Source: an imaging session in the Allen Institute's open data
# A motor cortex neuron that earned its water by glowing

For half an hour, one excitatory neuron in a mouse's motor cortex controlled the animal's water supply, and it seemed to get very good at the job. Its output tripled. The neuron brought the spout to the mouth on 104 trials in a row while the task was made harder step by step, until a sixth step defeated it.

Yet its bursts of firing had little to do with this success. The neuron's resting fluorescence crept up by about a quarter, through steady firing or a change in the optics, and the apparatus rewarded the extra light. The cell pushed just as hard between trials, when pushing earned nothing. The clearest task signals belonged to neighbours with no control over the reward. One fired when the mouse began to lick. Another fired most just after drinking ended, and seemed to do so more strongly as the drinks grew shorter.

## The cells and the task

The 26 cells, hand-picked under a two-photon microscope, lay about 150 micrometres deep in primary motor cortex, a depth that corresponds to upper layer 2/3. The mouse was a head-fixed, water-restricted female nearly eleven months old, whose earlier training is unknown. Pyramidal neurons in this layer combine input from sensory cortex and thalamus, excite one another, and drive the deeper cells that send commands to the brainstem and spinal cord.

Here, Camk2a-expressing excitatory neurons carried the calcium indicator GCaMP8s, tethered to ribosomes. In other work this tether confines the signal to cell bodies and largely removes light from surrounding axons and dendrites (Grødem and colleagues, Nature Communications, 2023). The cells also carried a light-gated channel, ChRmine, but no stimulation is recorded for this session. A "burst" below means a brief calcium transient well clear of the noise, probably several spikes. The median cell produced 3.5 a minute. "Resting glow" means the slowly changing brightness between bursts.

Each trial began with a tone and a spout 7 millimetres from its drinking position. Whenever one chosen cell, the conditioned neuron, was brighter than a fixed threshold, the spout advanced at a speed proportional to the excess. That excess is the neuron's "output", and the factor converting it to speed is the "gain". If the spout arrived within ten seconds, a lick released water. It arrived on 154 of 162 trials, and the mouse collected 146 rewards. The command sent to the spout followed this neuron better than any other throughout, which confirms both its identity and the timing of the recording.

In the published version of the task, mice learn within tens of trials. The conditioned neuron gains more activity than most neighbours, and brief bursts produce most of the spout's travel in the last second before reward (Daie and colleagues, bioRxiv preprint, 2026). This session went differently.

## Resting glow carried the spout

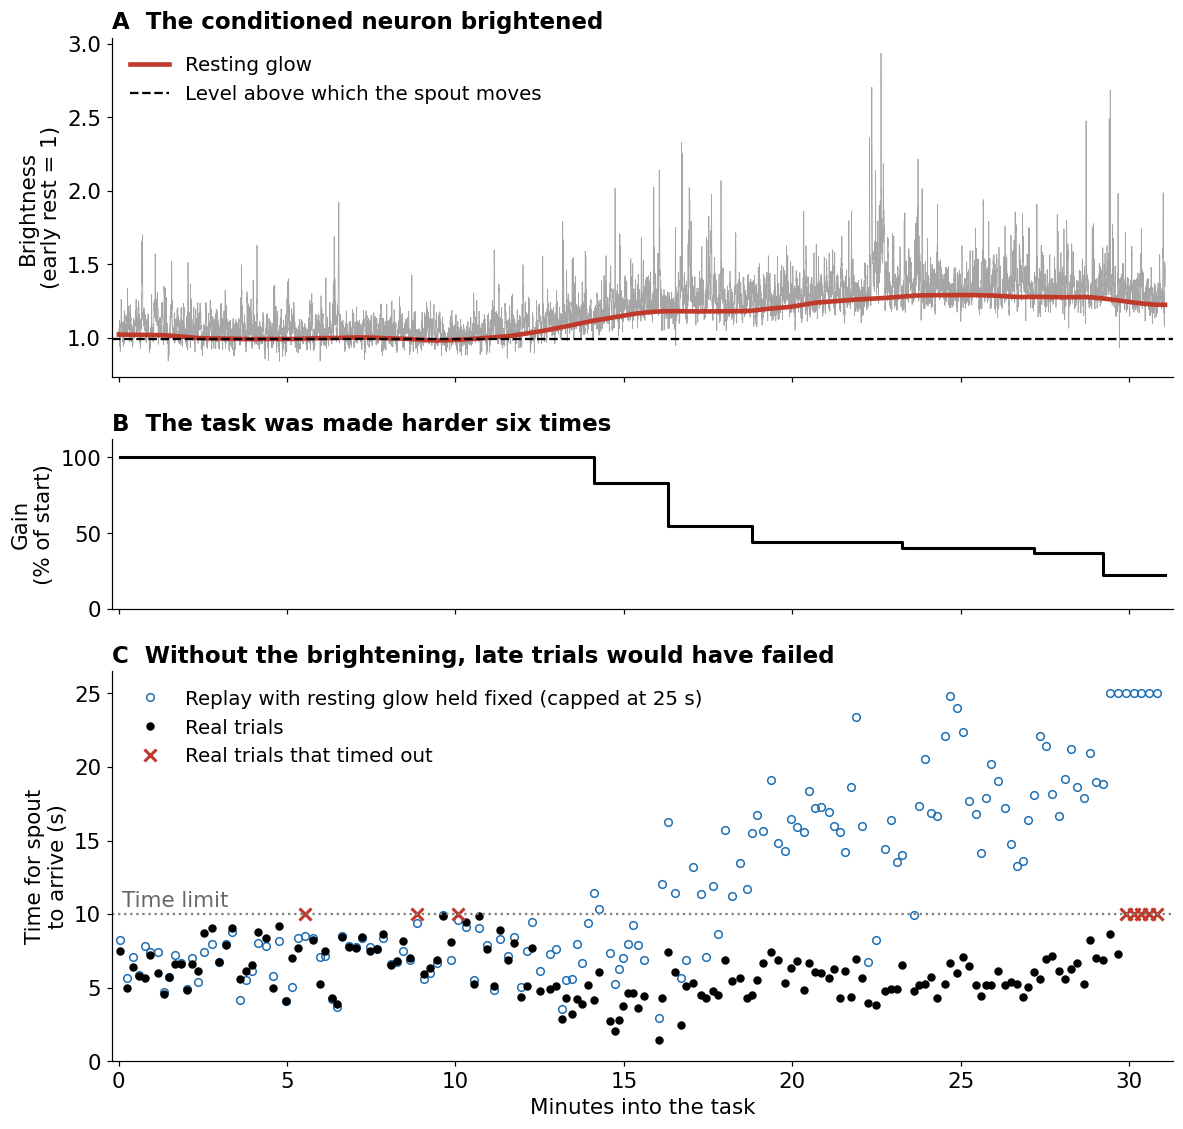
The conditioned neuron started with an easy job. Its resting glow lay within about 1% of the threshold, so even imaging noise nudged the spout forward, supplying about a third of the early output. Its signal during a rest period before the task, replayed through the same rule, would have succeeded on every attempt. In the first ten minutes the spout took a median of 6.9 seconds to arrive.

From about the eleventh minute the cell brightened (panel A), and by minutes 14 to 16 the trip took 4.0 seconds. From minute 14 the gain was cut step by step (panel B). In minutes 19 to 29, at only 37 to 44% of the original gain, the neuron completed all 56 trials in a median of 5.6 seconds. Its output was now 2.95 times that of the first ten minutes, and its resting glow was 27% higher.

Replaying altered versions of the cell's signal shows which part mattered. An unaltered replay matches real arrival times with a median error of 0.17 seconds. With every detected burst removed, all 56 late trials still succeed, about 0.4 seconds more slowly. With bursts kept but resting glow held at its early level, only 3 of the 56 succeed (panel C). The cell's early activity, placed on top of its late glow, succeeds on all 56.

The glow accounts for 85 to 98% of the growth in output, depending on whether it is taken to add to the bursts or to scale them. The reason is simple. When a cell rests almost exactly at threshold, a modest rise in its floor multiplies the excess, and it does so at every moment, whereas bursts are rare. The spout accordingly crept in, covering only 19% of its travel in the final second, close to the 17% expected at constant speed.

## The neuron did not brighten alone

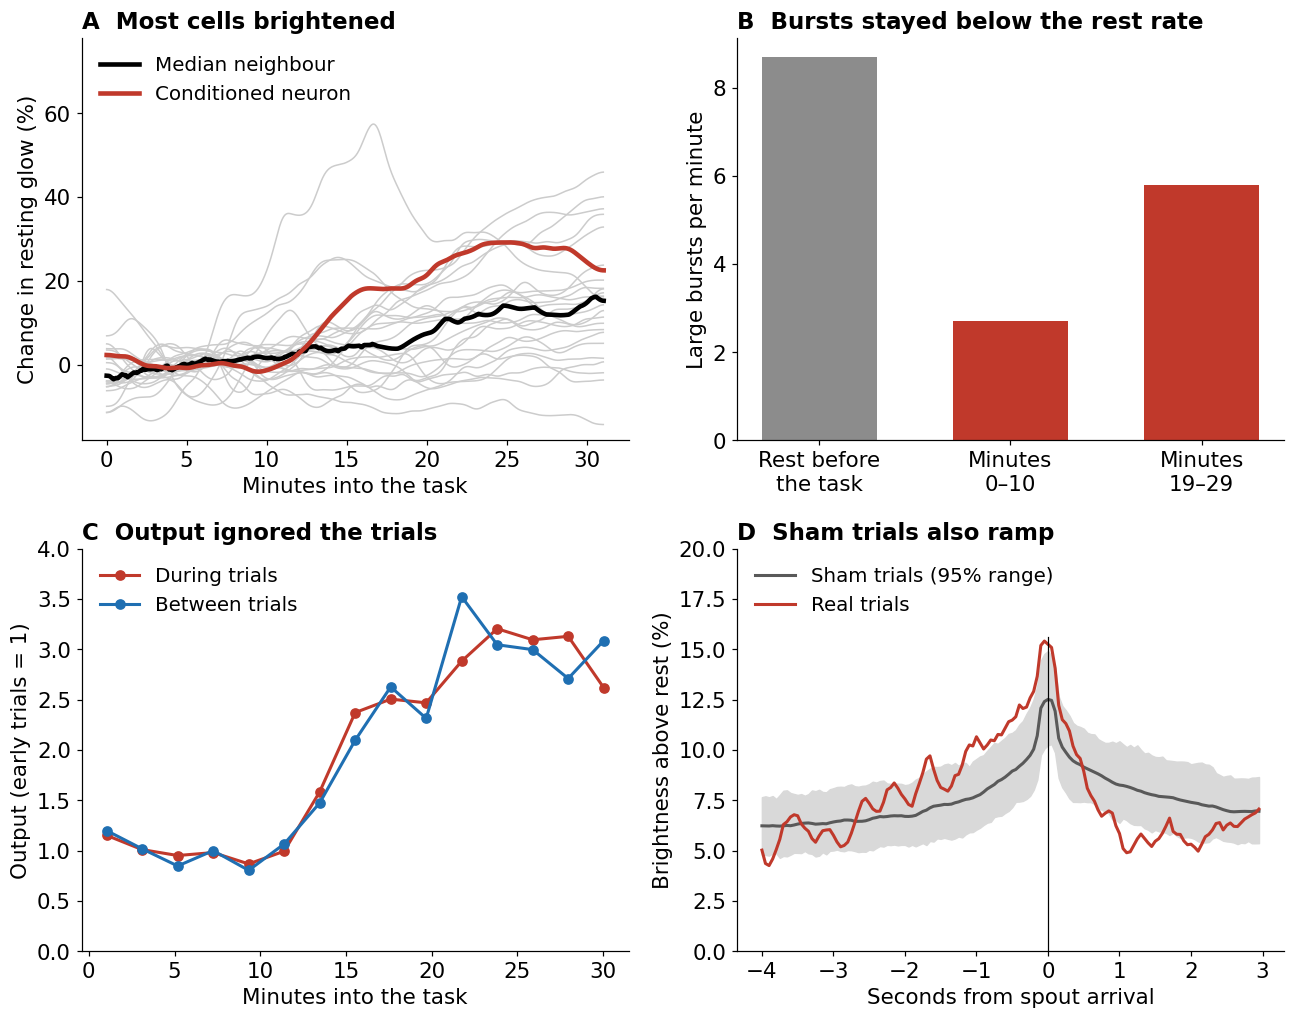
Did the neuron learn to fire steadily, or did it merely look brighter? Much of the evidence favours a change across the whole field. Of its 25 neighbours, 21 also brightened, the median neighbour by 12%, and five brightened as much as the conditioned neuron or more (panel A). Slow drift of the tissue relative to the focus could do this, brightening some cells and dimming others. The image did drift sideways by a few micrometres, though cells sensitive to such shifts brightened no more than the rest. Calcium in neighbouring cells could also have risen together, but their burst rates give no sign of it.

Some evidence points to a change in the cell itself. Between about minutes 10 and 16 it brightened by 19% while the median cell gained 4%, and only one neighbour kept pace. Its burst rate rose from 3.7 a minute early to 7.1 late, while the neighbours' average stayed level, at 3.6 and 3.7. With the field's shared brightening removed, 45 of the 56 late trials would still have succeeded, though slowly.

The rise in bursting is weak evidence of learning, however. Bursts came in spells lasting minutes, so the difference could be chance (p = 0.02 if each minute is independent, about 0.2 allowing for the spells), and a few neighbours increased by as large a factor. The neuron had also been at least as active before the task began. Large bursts, at least 30% above resting glow, came 8.7 times a minute in the 104 seconds of rest, 2.7 times early in the task and 5.8 times late (panel B). On that short sample, the cell may only have been recovering from a lull.

Optical drift and a real rise in firing may both have contributed. Steady low-rate spiking and better focus both lift a cell's floor, and this recording cannot divide the credit between them.

## The neuron pushed as hard between trials as during them

A neuron under skilled control should be active when activity pays. This one's output during trials and between them differed by less than 1%, give or take 9%, both early and late (panel C above). It produced 5.5 bursts a minute during trials and 5.6 between them. The tone did not recruit it. Indeed, none of the 26 cells burst reliably more often in the second after the tone.

Activity between trials even had a cost, because after a success the next trial could not start until the signal briefly fell quiet. None of 49 such waits exceeded three seconds in the first ten minutes. In minutes 12 to 19, as the cell brightened, 11 of 35 did, and one lasted 19 seconds.

The neuron did appear to ramp up before reward, but the task itself creates such a ramp: the spout is most likely to finish its trip when the cell happens to be bright. Sham trials, started at random moments in the same signal, show this (panel D). In the last second before arrival the cell was 11.9% above resting glow on real trials and 9.3% on sham trials, against a session average of 7.0%. Bursts in that second were equally common in both, at 8.7 and 8.5 a minute.

About half the ramp is thus a product of the rule. Much of the remainder comes from the brain shifting as the mouse starts to lick, which makes this cell look brighter. With movement accounted for, the gap between real and sham trials falls to about one percentage point and is no longer reliable (p about 0.08). Little is left to suggest an input that prepares the cell for reward.

A plausible reason for so little timing is that nothing demanded it. When the resting signal delivers water on nearly every trial, reward says little about which pattern of activity was useful.

## Bursts came before licks, probably by bringing the spout near

The mouse was following the spout. On 91% of rewarded trials its tongue made contact before the spout had finished moving, typically with 1.3 millimetres still to go.

Just before those first licks, from 1.2 to 0.2 seconds ahead, the conditioned neuron burst at 11.9 a minute. Sham trials matched for distance travelled gave 6.7 (p < 0.01). No other cell showed such a lead, and taken alone it looks like a command to lick.

The link depended on the spout, however. During the approach, 32 of 71 bursts (45%) were followed by a lick within 1.2 seconds, compared with 25% of all moments in that period. When the spout was parked within reach and the mouse was not licking, only 3 of 32 bursts were followed by a lick, against 17% of comparable moments. That comparison is imperfect, because a mouse that has just drunk has less reason to lick.

The influence probably ran through the outside world. A burst nearly doubled the spout's speed for a moment, and so often carried it into the range where licking began. A simulated mouse that licks according to the spout's distance alone reproduces about half of the effect, with 9.4 bursts a minute before its first licks. The real mouse may also have reacted to the sudden advance, but only licks that touched the spout were recorded, so the moment its tongue first came out is unknown.

## Two cells marked the start of licking

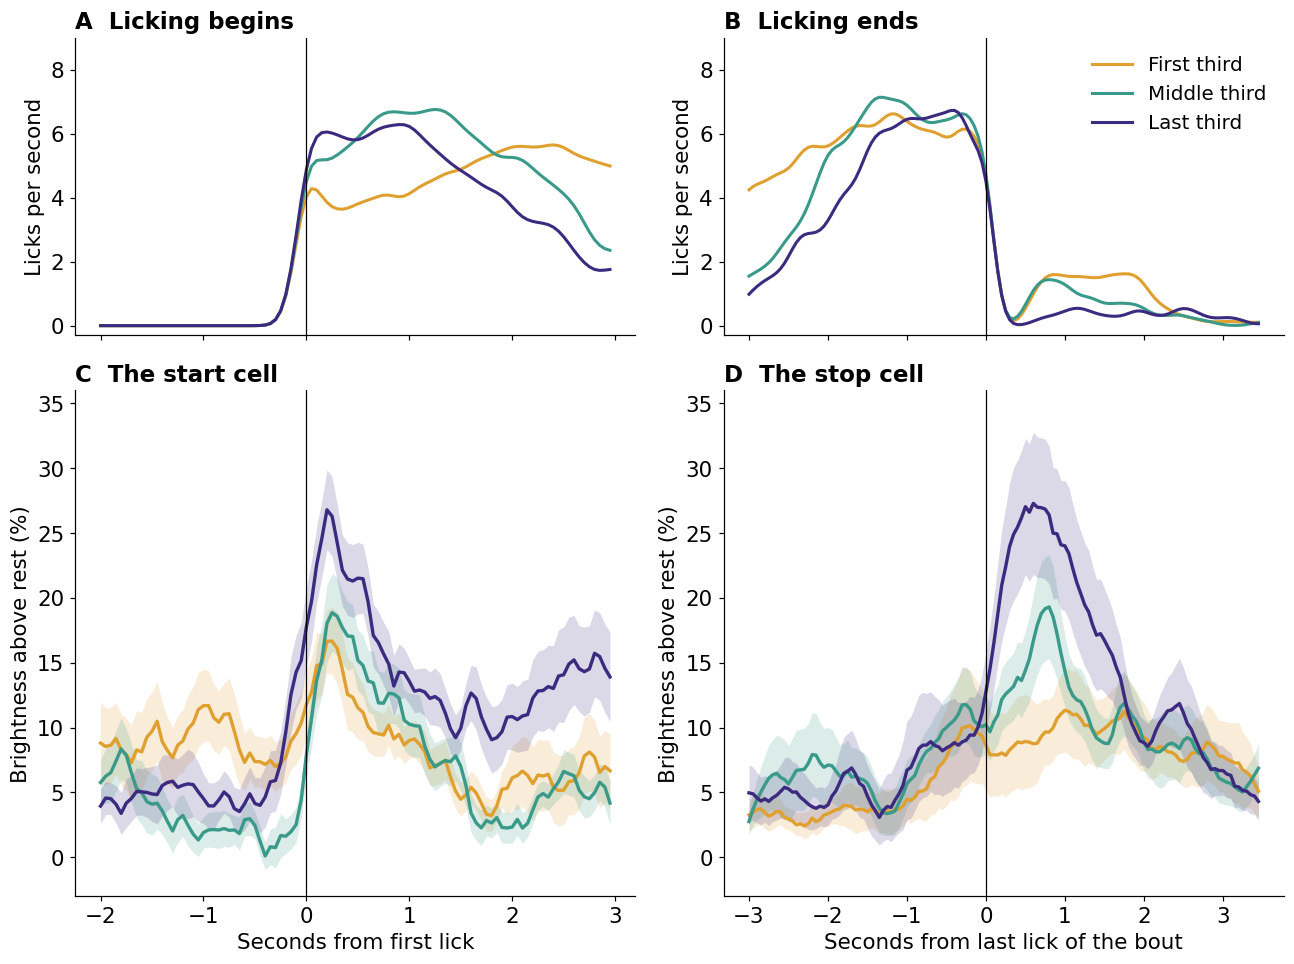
The figure shows licking (top) and two neighbouring cells (bottom) in successive thirds of the rewarded trials. Shading is the standard error.

Around the first lick of a trial, one cell tripled its burst rate, from 7 to 21 a minute. A second went from 5 to 14. Both increases exceeded those in all 5,000 comparisons with shuffled lick times, and both appeared in odd and even trials alike.

The stronger of the two, the "start cell", began to brighten roughly 0.1 seconds before the tongue touched and peaked 0.25 seconds afterwards, 16% above its preceding level (panel C). On average it was back down within 1.5 seconds, while the mouse was still licking five times a second. It therefore signalled the onset of a bout and faded as the bout went on.

Water was not the trigger. On 67 trials the first lick came more than a second before reward. There the cell brightened by 8% at the first lick and not at all when the water came. It also brightened by 10% at the start of 31 other licking bouts. Its response grew from 4% to 13% to 18% across the session, although the mouse also came to open its bouts with faster licking (panel A), and the cell became quieter beforehand.

The tongue must already be moving before it touches, so this timing does not show that the cell initiates licking. A copy of the motor command, or feedback from the jaw or an accompanying shift in posture, would fit.

The brain also moved by about 2 micrometres at these moments, and these two cells were the most sensitive of the 26 to that shift. Movement explains most of the second cell's average brightening, though not its extra bursts, so its case is the weaker. The start cell's response survived correction for movement, and it included discrete bursts on 24% of trials, against 7% by chance.

## A signal after drinking grew as drinking waned

The mouse's bouts of drinking shortened from a median of 2.4 seconds to 1.9 and then 1.3 across the three thirds, while the rhythm within a bout held near seven licks a second. After 29 minutes it stopped licking altogether. The last cut in gain came at about the same time, but the spout still arrived on the next three trials and was ignored. Fading thirst is the natural explanation, though it was not measured.

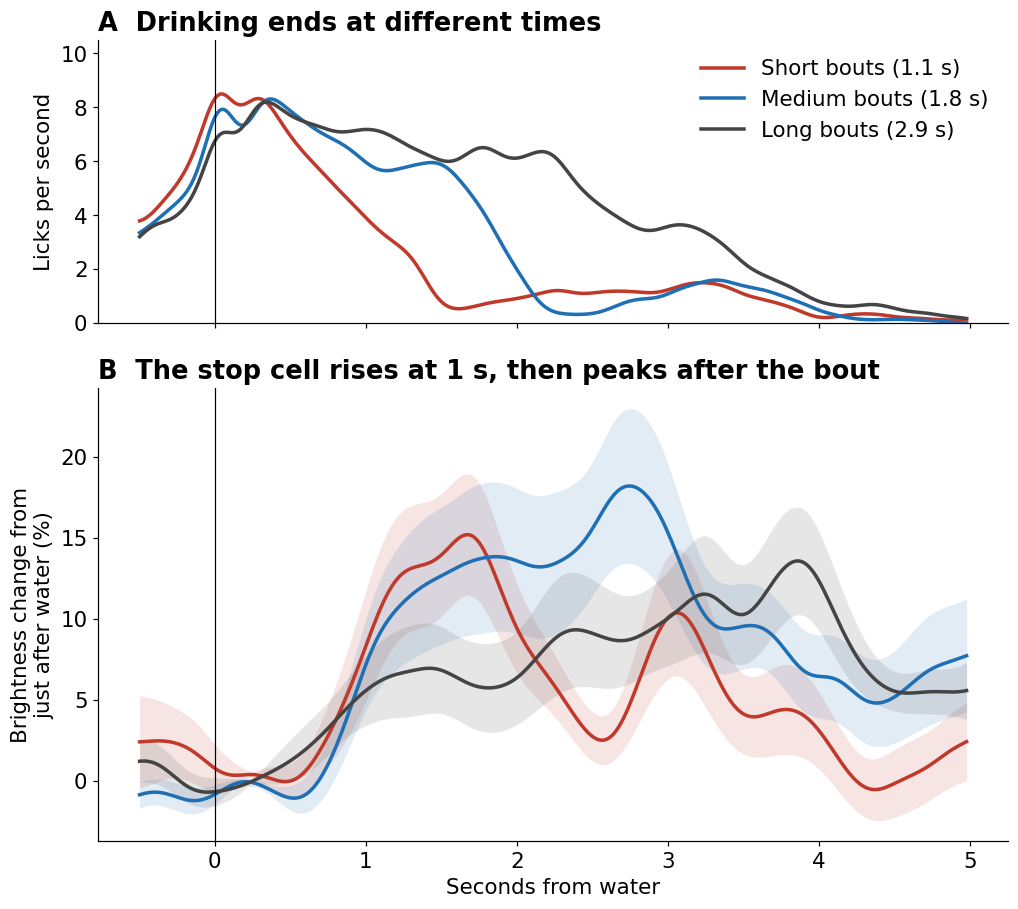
The most active cell in the sample, the "stop cell", was quiet at the start of drinking and busiest after its end. It averaged 10 bursts a minute overall, 3.7 in the first second after water, and 19 in the second after the last lick. Its peak moved with the behaviour. For bouts lasting about 1.1, 1.8 and 2.9 seconds (panel A), it came 1.6, 2.7 and 3.8 seconds after the reward (panel B), a lag of 0.5 to 0.9 seconds behind the last lick.

The cell did not wait for the tongue to stop, however. It began to rise about a second after water, however long the bout. In the 59 bouts that lasted over two seconds, its burst rate climbed from 2 a minute in the first second to 14 in the next, with the mouse still licking. Stopping added to this: between 1.5 and 2 seconds after water, it burst 22 times a minute if licking had ended and 10 if it had not. The cell thus reflected both the time since water and the end of the bout.

The response after the last lick was nearly absent at first (panel D of the previous figure). Relative to the cell's level at the start of the same trial, it measured 1%, 9% and 19% in successive thirds (p < 0.01 for the trend). A burst followed 10 of 49 bouts in the first third and 23 of 48 in the last. At other times the cell's burst rate barely changed, from 7.8 to 8.8 a minute, and those bursts kept their size. Better focus is therefore an unlikely cause. The growth also remained among bouts of similar length, and when the spout stayed still afterwards. A second cell showed a weaker version of the pattern.

The growth is less certain than the response itself. The cell was singled out from 26, and early bouts more often resumed after a pause. Among bouts that did not resume, the response rose similarly, from 2% to about 18%, but the trend was no longer statistically reliable (p > 0.1).

Signals at the boundaries of licking are known elsewhere. Cerebellar Purkinje cells ramp before bouts begin and before they end (Gaffield, Sauerbrei and Christie, eLife, 2022), and the cerebellum reaches motor cortex through the thalamus. The stop cell could receive such a signal, or be released from inhibition once the drop is taken. It could also follow whatever the mouse does next, such as swallowing or settling its paws. One guess is that this next act became more pronounced as the animal filled up.

## Neighbours mostly fired alone

At first sight the cells rose and fell together, with one shared pattern making up about a fifth of their ordinary fluctuations. That pattern jumped in step with the microscope's once-a-second motion adjustment, which marks it as largely instrumental. With it removed, the median correlation between two cells' bursts was 0.002. Summed over all pairs, bursts coincided only about a quarter more often than chance predicts.

The conditioned neuron had one detectable partner. Twenty of its 178 bursts fell within a quarter of a second of that cell's bursts, where about seven were expected. Their frame-to-frame noise was essentially unrelated, so they were not the same patch of image measured twice. Shared input or a local connection could link them.

The task organised little of the remaining activity. Tone, reward and the starts and ends of licking together predicted at most 3% of any cell's fluctuations on held-out trials, a figure lowered by imaging noise. Even the start and stop cells gave no detectable burst on most bouts. This fits a sparse layer in which different inputs bring different cells to threshold, and in which any one cell reports an event only some of the time.

## What this session shows

In this one mouse, the neuron that controlled the water gave little sign of timing its activity to the task, while a few neighbours tracked the start of licking and the later part of each drink. Whether reward raised the conditioned neuron's steady firing remains open. Settling that would take a record of its spikes, or a structural marker imaged alongside the calcium signal. What is established is that a 27% rise in one cell's resting light was enough to produce the outward appearance of learning: faster trials, followed by continued success as the task grew harder.

